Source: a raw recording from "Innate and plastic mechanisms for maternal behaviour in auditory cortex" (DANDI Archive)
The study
The authors image calcium in excitatory or inhibitory neurons of the auditory cortex of female mice while playing pure tones, recorded pup distress calls, or calls morphed in tempo. They ask how much of the cortex's sensitivity to pup calls is innate, and how experience with pups and oxytocin shape it.

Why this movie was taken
It is one of many recordings from virgin females followed from the pup-naive baseline through co-housing with a mother and litter, with retrieval tested every 12 h. This female (C57BL/6) was imaged in vivo 24 h after she first retrieved pups. Calls with changed intervals between syllables were played; the session name suggests a set based on call 71b, but sound times are not stored. Single grey two-photon panel: a calcium indicator (type not recorded) in inhibitory neurons, brighter as calcium rises with firing. The clip lasts 59.14 s (232 frames, about 0.26 s apart), cut from raw frames 835-1068 of 2020. It is a 3-frame running mean (0.8 s) with slight smoothing, so fast events are blurred; contrast is fixed. Motion and bleaching are not corrected. Scale is not recorded; the picture may be rotated or mirrored. The excerpt was not chosen for its content and may be uneventful.

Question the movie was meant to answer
Do inhibitory neurons change brightness while calls of different tempo are played, and if so which cells and when?

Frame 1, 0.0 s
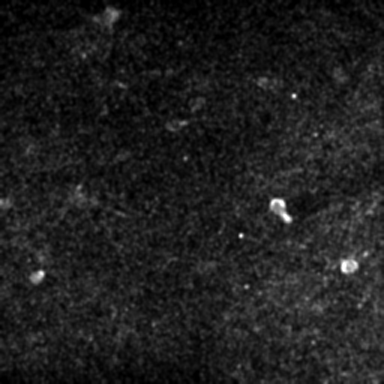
Inhibitory interneurons of the auditory cortex are on view, a sparse minority of cortical neurons that release GABA onto excitatory cells and onto each other, shaping when and how strongly those cells answer sound. When an interneuron fires, calcium enters through voltage-gated channels and binds the indicator; the signal rises quickly and decays over roughly a second, so it reports bursts of spiking better than single spikes. Pup calls are trains of syllables, and in other work maternal experience alters cortical excitation and inhibition around such calls. Here the question is whether inhibition in a female that began retrieving 24 h ago follows calls of altered tempo.

At this moment three somata stand out: one extends a thick proximal process, probably a dendrite, a second lies nearby, and a third sits far across the field. The first two show bright cytoplasmic rims around dimmer centres, as expected when the indicator is kept out of the nucleus, which suggests healthy cells. Several fainter somata lie at rest or partly out of focus within a weak haze of neurites, while small bright puncta may be processes cut in cross-section, or autofluorescent granules. One frame cannot separate firing from high indicator expression, so these levels serve as the baseline.

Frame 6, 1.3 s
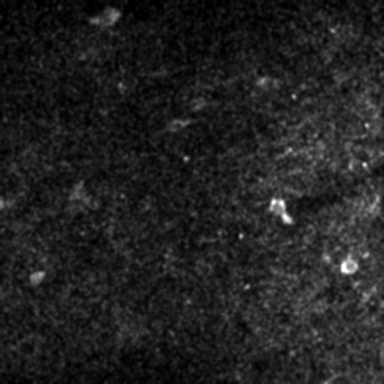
The interneurons show no clear calcium transient in this interval; more likely the brain shifted slightly in depth, so the plane now cuts the same cells at a different level. The bright soma with the thick process nearly keeps its overall brightness while its rim opens from a smooth arc into two lobes. The round soma nearby now shows a short stub, probably the base of a dendrite, and a faint spindle-shaped cell reveals more of its tapering processes. Small puncta fade from about 0.5 s while others appear on the side of the field near the two bright cells, which fits thin structures leaving and entering focus.

The neuropil on that side also brightens, mostly after 0.8 s. Calcium entry into dendrites and axons during shared input could contribute, but the simultaneous changes in cell outline favour movement. The far soma dims by about a quarter; calcium clearing after earlier firing or loss of focus could each do this, so the opening frame is only a provisional baseline.

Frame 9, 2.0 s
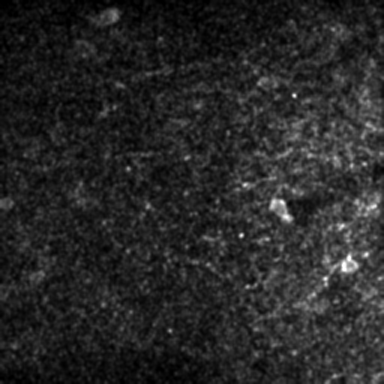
The cortex is probably still shifting in depth past the focal plane, so the interneurons are being cut at a new level rather than firing together. The round soma gains a long, beaded neurite that emerges by about 1.8 s and can be followed far from the cell by 2.0 s, while its rim brightens little. Beaded dendrites are common in cortical interneurons, so this is probably a dendrite coming into focus. Its stub also becomes more distinct, supporting a second process there.

Meanwhile the far soma and the spindle-shaped cell fade steadily, and the soma with the thick process loses its two bright lobes and dims. Calcium decay could contribute, but thin neurites sharpen across the field as these cell bodies fade, which favours movement. The haze noted earlier is now partly resolving into separate fibres, so shared neuropil activation looks less likely, though local dendritic calcium cannot be excluded. No call response can be assigned yet.

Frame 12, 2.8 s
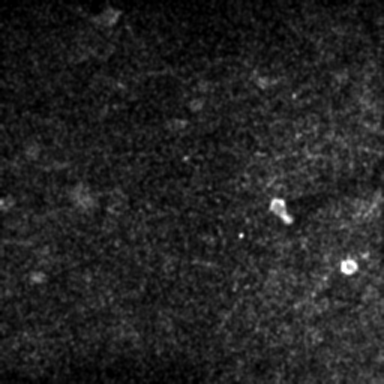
The cortex is probably still moving through the focal plane, now leaving a level rich in neurites for one that cuts through more cell bodies. The round interneuron's beaded dendrite fades and its stub all but disappears by 2.8 s, while its cytoplasm closes into a bright ring around the dimmer nucleus, as expected of a cut nearer mid-soma. Elsewhere several faint somata emerge, mainly in the last quarter second, as fine fibres and haze fade. Such opposite changes fit a depth shift better than network activity.

The dark gap beside the soma with the thick process stretches into a band, and this is probably a blood vessel, which contains no indicator. Its new outline cannot be calcium and also suggests movement, although a change in vessel diameter is possible.

The soma with the thick process regains a brighter, sharper rim. The round cell as a whole brightens by about a third since 2.0 s, its nuclear centre included. A calcium rise there is therefore possible on top of the refocusing, but the two cannot be separated.

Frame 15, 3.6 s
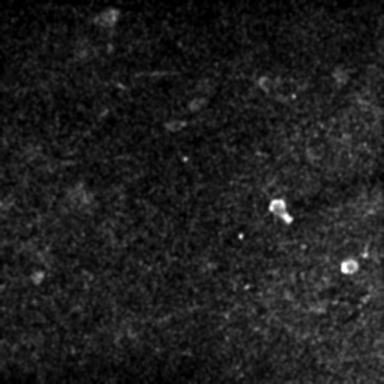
The interneurons still show no firing event that can be separated from movement; the cortex is probably drifting to a level that cuts several cell bodies through their nuclei. The round cell's nuclear profile widens, mostly after 3.1 s, as its cytoplasm thins and dims on one side. Falling calcium could dim that rim, but the changed outline fits a new section better, and suggests the cut at 2.8 s was not yet at mid-nucleus. At the same time, two faint somata in mid-field sharpen into dim-centred profiles, and a third becomes a crescent, so nuclear exclusion of the indicator probably holds in weakly labelled cells too.

The cell with the thick process briefly shows a thin neurite at its opposite pole, clearest at 3.1-3.3 s. It may have a bipolar or multipolar arbor, but this cannot identify its subtype. The neuropil around both bright cells dims gradually; waning dendritic and axonal calcium could contribute, but other fibres sharpen meanwhile.

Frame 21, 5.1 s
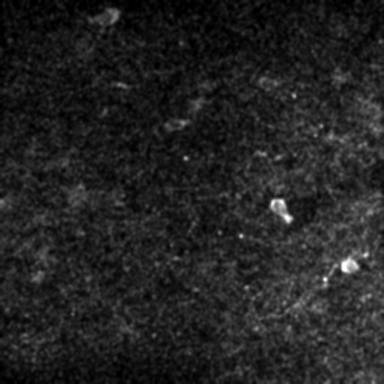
The cortex is probably moving back toward the level seen near 2.0 s, so the interneurons are again changing in section rather than clearly firing. The round cell's beaded neurite returns from about 4.1 s and strengthens to 4.9 s, far too fast for growth. Meanwhile its dim nuclear centre fills in, mostly after 4.4 s. If the indicator stays outside the nucleus, this fits a cut passing from mid-nucleus into the cytoplasm above or below it, though rising calcium could add to the brightness. Farther out, a faint fibre emerges in line with the neurite and may be its continuation.

The cell with the thick process changes in a different way: its profile narrows, its rim thins and its nuclear centre lengthens toward the process. The presumed vessel beside it becomes a broader dark patch, and the far soma fades again. The recurring neurite strengthens the case for back-and-forth movement, perhaps from posture or locomotion, and still no call response can be assigned.

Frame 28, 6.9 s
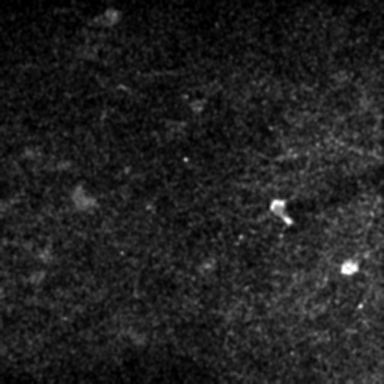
The cortex is probably swinging through the level that held the round interneuron's beaded dendrite and on to another. The round cell's nuclear centre briefly reopens at 5.4-5.6 s, then fills in. By 6.9 s the soma is compact and uniformly bright while its dendrite has faded away, mostly after 6.4 s. A burst of firing could brighten the soma, but would not normally erase its dendrite, so a cut through the cytoplasm capping the nucleus is likelier, with added calcium still possible.

The cell with the thick process changes over the same period, its closed rim breaking into two lobes. They resemble those at 1.3 s, but the surrounding fibres do not, so the plane has reached a new level and has not simply retraced its path. The nearby punctum falls to less than half its opening brightness.

Across the field, a faint soma first shows a short taper at about 5.6-6.1 s, then spreads into a broader, brighter body without a dim centre. Calcium may contribute, but the process-then-body order fits refocusing. The far soma fades and one mid-field soma almost vanishes, so there is no shared response that could be assigned to a call.

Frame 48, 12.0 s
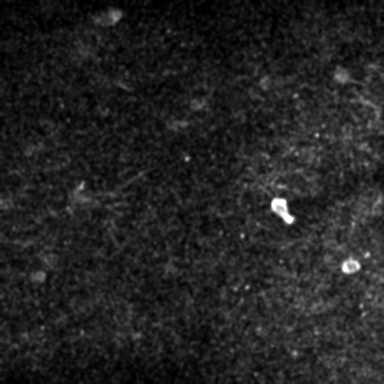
The cell with the thick process and a distant soma give the best candidates so far for firing. The thick-process cell stays dim-centred from about 7.7 to 11.3 s, then brightens by about 60% by 12.0 s along both rim and process, with its nuclear centre shrinking. Calcium entering soma and proximal dendrite during a burst of spikes could do this. The distant soma, barely visible at 11.3 s, more than doubles in brightness over the same 0.7 s, beyond anything it showed during the earlier depth shifts. The round interneuron keeps its ring and nearly the same brightness, so the input, if there was one, reached some of these cells and not others.

Before this the cortex was still moving in depth: the round cell's beaded dendrite returns at 8.4-8.7 s, brighter than before, then largely fades by 10.0 s. At 12.0 s fine fibres sharpen around the brightening cell and beside a faint soma across the field, while the nearby punctum dims, so some refocusing overlaps. Whether the brightness decays while the outlines hold should help separate calcium from movement; without sound times, no call can be linked to it.

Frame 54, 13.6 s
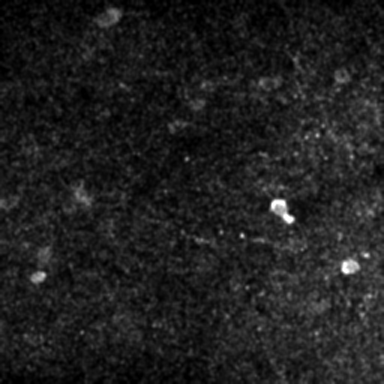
The distant soma and the cell with the thick process strengthen as candidates for firing. The distant soma reaches about three times its resting brightness at 12.5-12.8 s, then loses most of the gain within a second while staying a round, later ring-shaped, body. The thick-process cell peaks at 12.3-12.5 s, its dim centre nearly filling, partly because the display is saturated, then drops most of the way back by 13.6 s with much the same outline. This rise and slower decline is what spike bursts followed by calcium clearance would produce.

The far soma of the opening frames, now small and compact again, starts slightly later: it is unchanged at 12.0 s, nearly triples by 12.8 s and only partly fades by 13.6 s. Fibres near the thick-process cell peak in the same second, so several interneurons probably shared an input, or fired in close succession.

The cortex was probably also moving in depth. The fibres fade while a broken, beaded neurite emerges between cells after about 13.1 s, a faint soma appears by 13.6 s, and the round interneuron's nuclear centre fills in. Refocusing may shape part of each rise, and none can be tied to a call.

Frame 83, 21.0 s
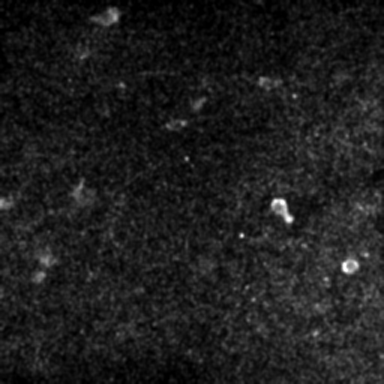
The cell with the thick process and the small far soma probably fire again early in this interval. The thick-process cell rebrightens from 13.8 s to a second peak at 14.3-14.8 s, its outline little changed, then declines over several seconds toward baseline. The small soma climbs again at nearly the same time, peaking near 14.8 s. A paired second rise in separate cells fits renewed shared input, while the distant soma, back near rest by about 15 s, does not join.

The small soma remains bright to about 16.1 s, then dims mostly by 17.4-18.4 s. One burst would normally clear sooner, so repeated firing probably sustained it, though it may also have left focus: the faint soma touching it and the edge soma become clearer as it fades. By 21.0 s the thick-process cell's rim is thinner and a narrower neck links soma to process, a change of section that calcium alone would not make.

The beaded neurite disappears by 14.8 s, while the round cell's nucleus reopens, partly fills near 18.4 s and is clear again at 21.0 s. The nearby punctum dims and recovers along the way. The cortex therefore still shifts in depth, and no call response can be assigned.

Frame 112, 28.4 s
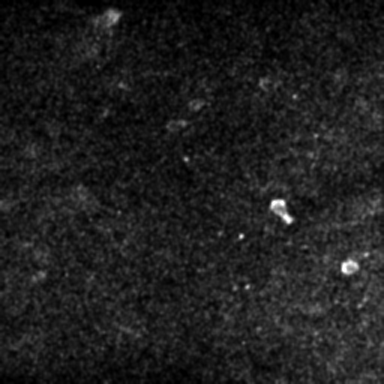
The thick-process interneuron gives no clear burst in this interval. Its rim and process stay bright for over seven seconds, apart from a sudden drop of about a quarter at 24.8 s that recovers by 25.6 s. The drop is faster than calcium usually clears and thins the whole cell, so it is probably movement. Calcium from one burst would have cleared by then, so the steady level probably reflects strong indicator expression or high resting calcium, though sustained firing could also hold it up.

The round cell dims to about 22.8 s, then brightens slowly to about 26.6 s and partly falls again. Its beaded dendrite reappears at 21.8-22.5 s and again at 26.4 s, so changing focus overlaps this slow rise; calcium is possible but not shown.

On the far side, a soma at the field edge and the one with a tapering process fade mostly by 24.6 s. The latter partly returns near 27.1 s as a broad haze without its taper, which suggests a different section. The fainter member of the touching pair also weakens. A mid-field soma meanwhile opens into a dim-centred profile, so the cortex has probably drifted or tilted slightly. None of this points to a shared call response.

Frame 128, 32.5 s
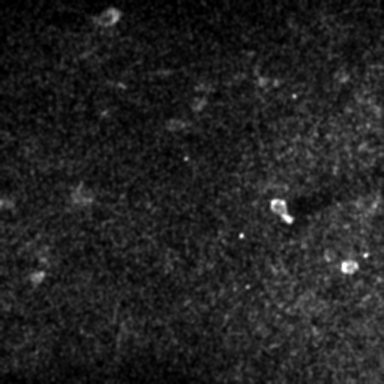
The cortex is probably drifting back toward the level that held the far-side interneurons, which return one after another instead of firing together. The tapering soma reappears with its process at 29.2-29.7 s, then becomes a broader body, repeating the process-then-body order seen near 5.6-6.9 s. The edge soma returns by about 31.2 s. This supports the earlier view that these cells had left focus rather than fallen silent.

The small soma of the touching pair brightens mostly by 31.2 s and stays up for over a second; continued firing could contribute, but its return alongside the others fits refocusing. A larger, side-tapered soma at the far margin, distinct from that pair, brightens modestly to about 28.9 s, fades by 30.0 s, and opens from a compact patch into a rim around its nucleus, while the mid-field soma loses its dim centre. Fine neurites sharpen briefly near 29.7 s, and a faint ring, probably another soma, emerges beside the round cell by 32.5 s.

Both bright interneurons hold nearly steady, without a clear burst, so no call response can be assigned.

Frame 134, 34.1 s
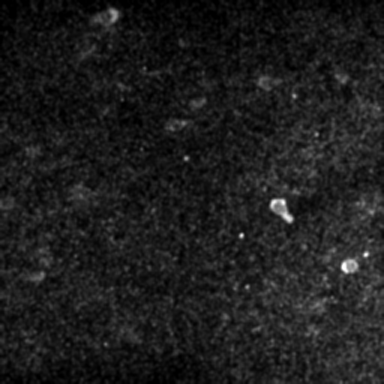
The cortex is probably drifting in depth again, undoing part of the refocusing that had just brought the far-side interneurons back. The tapering soma loses its short process and becomes a faint haze, while the edge soma and the small member of the touching pair dim, the latter mostly by 33.0 s. Calcium clearance could explain that last fade, but not why other cells change shape in the same interval: a mid-field soma reopens around a dim centre, and a cluster of spots farther off merges into a broader cell body.

The round interneuron settles into an even ring, and the cell with the thick process shows a wider nuclear centre and a smoother neck into its dendrite, both without a burst-like rise and decay. The faint ring beside the round cell shrinks to a small spot by 32.8-33.0 s and is nearly gone by 33.5 s, so calling it a soma is less secure; it may have been a cell's edge or looping neurites. No call response can be assigned.

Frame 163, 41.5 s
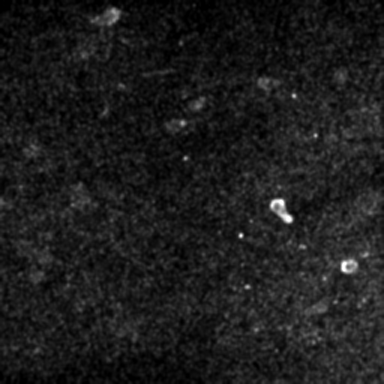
The cortex probably makes another brief excursion through the focal plane and returns, while neither bright interneuron shows a convincing burst. Around 36.6 s the round cell's nuclear centre fills in and the cell with the thick process becomes lobed and dimmer, just as the nearby punctum drops to about half. By 38.9 s the punctum and both rims have recovered their shape, which fits a shared change of plane better than independent firing. The thick-process soma stays somewhat dimmer until about 39.7 s, so slow calcium clearance could add a little.

On the way back, the round interneuron shows a thin neurite at 38.9 s that passes through the punctum beside it. That spot is therefore probably its dendrite, usually cut in cross-section, not an autofluorescent granule. It leaves the soma on the side opposite the long beaded neurite, so the cell has at least two processes.

By 41.5 s the thick process brightens modestly and both nuclear centres look darker. Some calcium entry is possible, but the large side-tapered soma's centre fills in and a straight distant fibre sharpens meanwhile, so refocusing remains likelier. No call response can be assigned.

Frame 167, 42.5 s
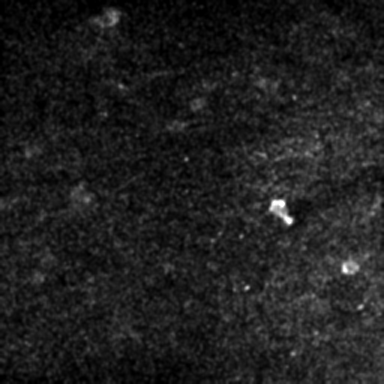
The cortex probably makes another quick excursion through the focal plane, so the two bright interneurons are cut at a new level. Mostly by 42.0 s, both lose their dark nuclear centres. The round interneuron fills in while its rim dims, which a burst should not do; a cut through cytoplasm nearer the nuclear cap fits better. The cell with the thick process breaks into lobes above a narrower neck, and its soma brightens by about a tenth and stays up. A small calcium rise is therefore possible in that cell, but its changed outline does not let it be separated from refocusing.

Several puncta fade in step with this, the nearest to well under half, and the spindle-shaped cell and mid-field somata weaken, while the large side-tapered soma regains a dim centre. From 42.0 to 42.2 s, curved fibres and haze emerge in the neuropil beside the thick-process cell. Calcium entering dendrites and axons during shared input could contribute, but these fibres appear as other structures disappear. They are not the fibres of the neurite-rich level near 2.0 s; the surroundings look more like those near 6.9 s. No call response can be assigned.

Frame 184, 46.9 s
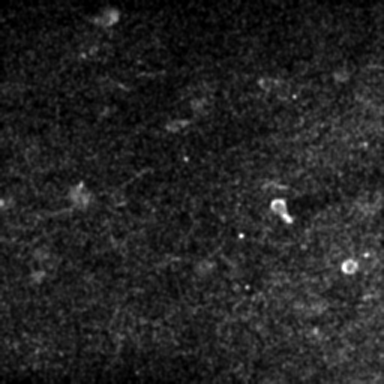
The cortex is probably returning from its excursion, again cutting both bright interneurons through their nuclei. Both also brighten and fade, one after the other. The thick process peaks at 42.8-43.3 s and dims by 45.1 s, while its soma falls by about a quarter as the rim closes. That could be a modest burst followed by calcium clearance, but similar levels occur when the surroundings are cut alike, so refocusing may suffice.

The round interneuron brightens by about half, from 42.8 to 44.0-44.5 s, dims by 45.3-46.1 s, and settles into an even ring by 46.9 s. A spike burst could produce that rise and fall, making it a weak candidate for firing. But its nuclear centre also changes, and the presumed dendrite beside it appears as beads at 43.3 s, shrinks to a spot at the somatic peak, then strengthens as the soma dims, so movement clearly overlaps.

Across the field, the tapering soma and its process return mostly by 45.3-46.1 s, and the edge soma by 46.9 s. Their staggered return, with nearby fibres and a faint soma emerging, repeats the earlier refocusing, so no call response can be assigned.

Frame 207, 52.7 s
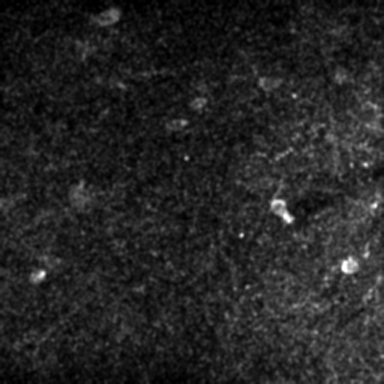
Two far-side interneurons are this interval's best candidates for firing. The small soma of the touching pair brightens by 48.9 s, dips at 49.7 s, then climbs to a strong peak near 51.7 s and remains bright at 52.7 s. The dip probably reflects movement, because the nearby punctum and mid-field somata weaken with it. A mid-field soma next to the spindle-shaped cell rises slowly from 50.4 s, then peaks at 52.0-52.2 s at about twice its resting brightness and has faded by a third at 52.7 s. Its spindle-shaped neighbour, the tapering soma and both bright cells show no matching rise, so a plain depth shift explains this poorly. Spiking in these two cells within about half a second is likelier, perhaps from shared input.

The cortex then probably shifts toward the neurite-rich level seen near 2.0 s. By 52.7 s the round interneuron, its nuclear centre already partly filled since 49.7 s, shows a stub again, and the presumed dendrite beside it lengthens. The thick-process cell regains the thin neurite at its opposite pole, strengthening the case for at least two processes. Beaded fibres and haze emerge nearby as the tapering soma fades; shared dendritic calcium may add to this, but no call response can be assigned.

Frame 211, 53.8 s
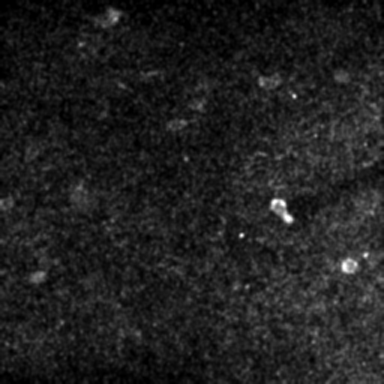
The cortex is probably leaving the neurite-rich level and again cutting the two bright interneurons through their somata. The round cell loses its stub and opens into a ring around its nucleus by 53.8 s, while the presumed dendrite beside it shortens to a spot by about 53.3 s. The thick-process cell loses its opposite neurite mostly by 53.5 s, yet its rim and process stay bright. The dark band of the presumed vessel lengthens as the beaded fibre and haze fade. Falling dendritic calcium could dim that neuropil, but not redraw the cells and vessel.

The small soma of the touching pair dims mostly by 53.3-53.5 s and keeps a similar oval outline. The mid-field soma that peaked half a second after it falls back to its resting level by 53.3-53.5 s as well. Together with their rises, this fits spiking followed by calcium clearance in both, so they remain firing candidates. However, the decay coincides with the shift of plane, so it does not settle the matter on its own. No call response can be assigned.

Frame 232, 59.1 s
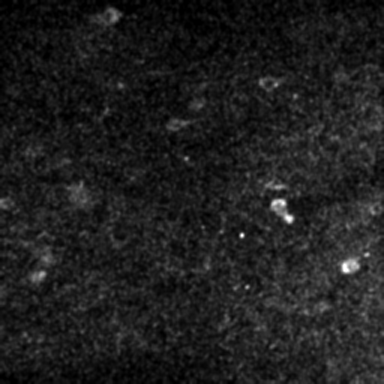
Several far-side interneurons brighten in quick succession, the second clear cluster of likely activity in this movie. The small soma of the touching pair rises by 54.8 s, partly fades, then peaks again at 57.3 s. The edge soma doubles to a peak near 57.1 s, the small soma's partner peaks at 57.6 s, and the spindle-shaped cell almost doubles by 57.9-58.1 s. The edge and spindle-shaped cells exceed their brightness whenever their surroundings were cut alike, and all four fall back within one to two seconds. Shared input or firing in sequence could do this; refocusing probably contributes, mainly in the touching pair, whose two cells rise together.

The round interneuron's nuclear centre fills by 55.6-56.3 s as its presumed dendrite fades, then partly reopens as the dendrite returns, again suggesting movement. The thick-process soma brightens by about a fifth at 55.3 s and fades by 56.6 s, no more than refocusing has produced before. Its neck narrows, and a short fibre emerges beyond its opposite pole by 58.4 s.

These interneurons therefore probably fire intermittently, sometimes in groups, but uncorrected depth motion and missing sound times leave tuning to call tempo unresolved.

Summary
Cortical inhibitory interneurons release GABA, shaping how strongly and when neighbouring cells answer sound. Spiking admits calcium, which brightens the indicator. Two bright interneurons and several fainter ones remain in view, many with dim nuclei suggesting that the indicator is excluded there. Many changes reflect depth movement: the round cell's beaded neurite appeared near 2.0 s, vanished by 2.8 s, and returned by 5.1 s, at 8.4-8.7 s and at 26.4 s, too fast for growth. Other excursions occurred near 6.9, 36.6 and 42.0-42.5 s.

Three episodes look like activity beyond movement. At 12.0-12.8 s a distant soma tripled in brightness and faded within about a second, the thick-process cell rose by well over half, and the small far soma of the touching pair nearly tripled; the last two rose again near 14.8 s. At 51.7-52.2 s the small soma and a mid-field soma each roughly doubled. At 57.1-58.1 s the edge soma, the touching pair and the spindle-shaped cell peaked one after another. The round cell's rises at 3.1, 7.2 and 44.0 s are weaker candidates.

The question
This movie answers the question only partly. Inhibitory neurons do change brightness, and some changes exceed what movement explains. The best candidates are the distant soma at 12.5 s, the thick-process cell at 12.3 s and again less strongly at 14.8 s, the mid-field soma at 52.2 s, the edge soma at 57.1 s and the spindle-shaped cell at 57.9 s. Each was brighter than at other moments when its surroundings were cut alike. The small soma at 12.8, 51.7 and 57.3 s is likely but less certain, because its brightness follows focus more closely. At 42.5 s, puncta and cell outlines change together, showing how movement mimics activity; in other work, depth shifts of a few microns alter micron-sized structures far more than somata [PMC7318612]. The movie cannot answer whether any cell follows calls or their tempo: sound times are missing, and the running mean blurs syllable-scale events.

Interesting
1. Likely activity comes in clusters of two to four cells within about a second, at 12.0-12.8, 51.7-52.2 and 57.1-58.1 s, with other cells silent. Shared input, a call or a change in the animal's state could recruit them together. Confidence is moderate that several cells fired, low that the cause was sound. Stimulus times with depth-corrected imaging and a calcium-independent marker would test it.

2. The thick-process cell holds a strong signal from 21.0 to 28.4 s, apart from a brief dip at 24.8 s. High indicator expression is probable; high resting calcium or sustained firing is possible, and confidence in choosing between them is low. Cell-attached recording during imaging, or a ratiometric indicator, could separate them.

3. Depth excursions recur. Some return to a level seen before, as near 6.1 and 52.7-53.3 s, which resemble 2.0 s; others, as at 6.9 s, reach a different one. Brief posture changes or locomotion may move the cortex, and such states can alter interneuron firing in other work. Movement is fairly certain; its cause is a guess. Tracking the body, pupil and running alongside depth-corrected imaging would test it.

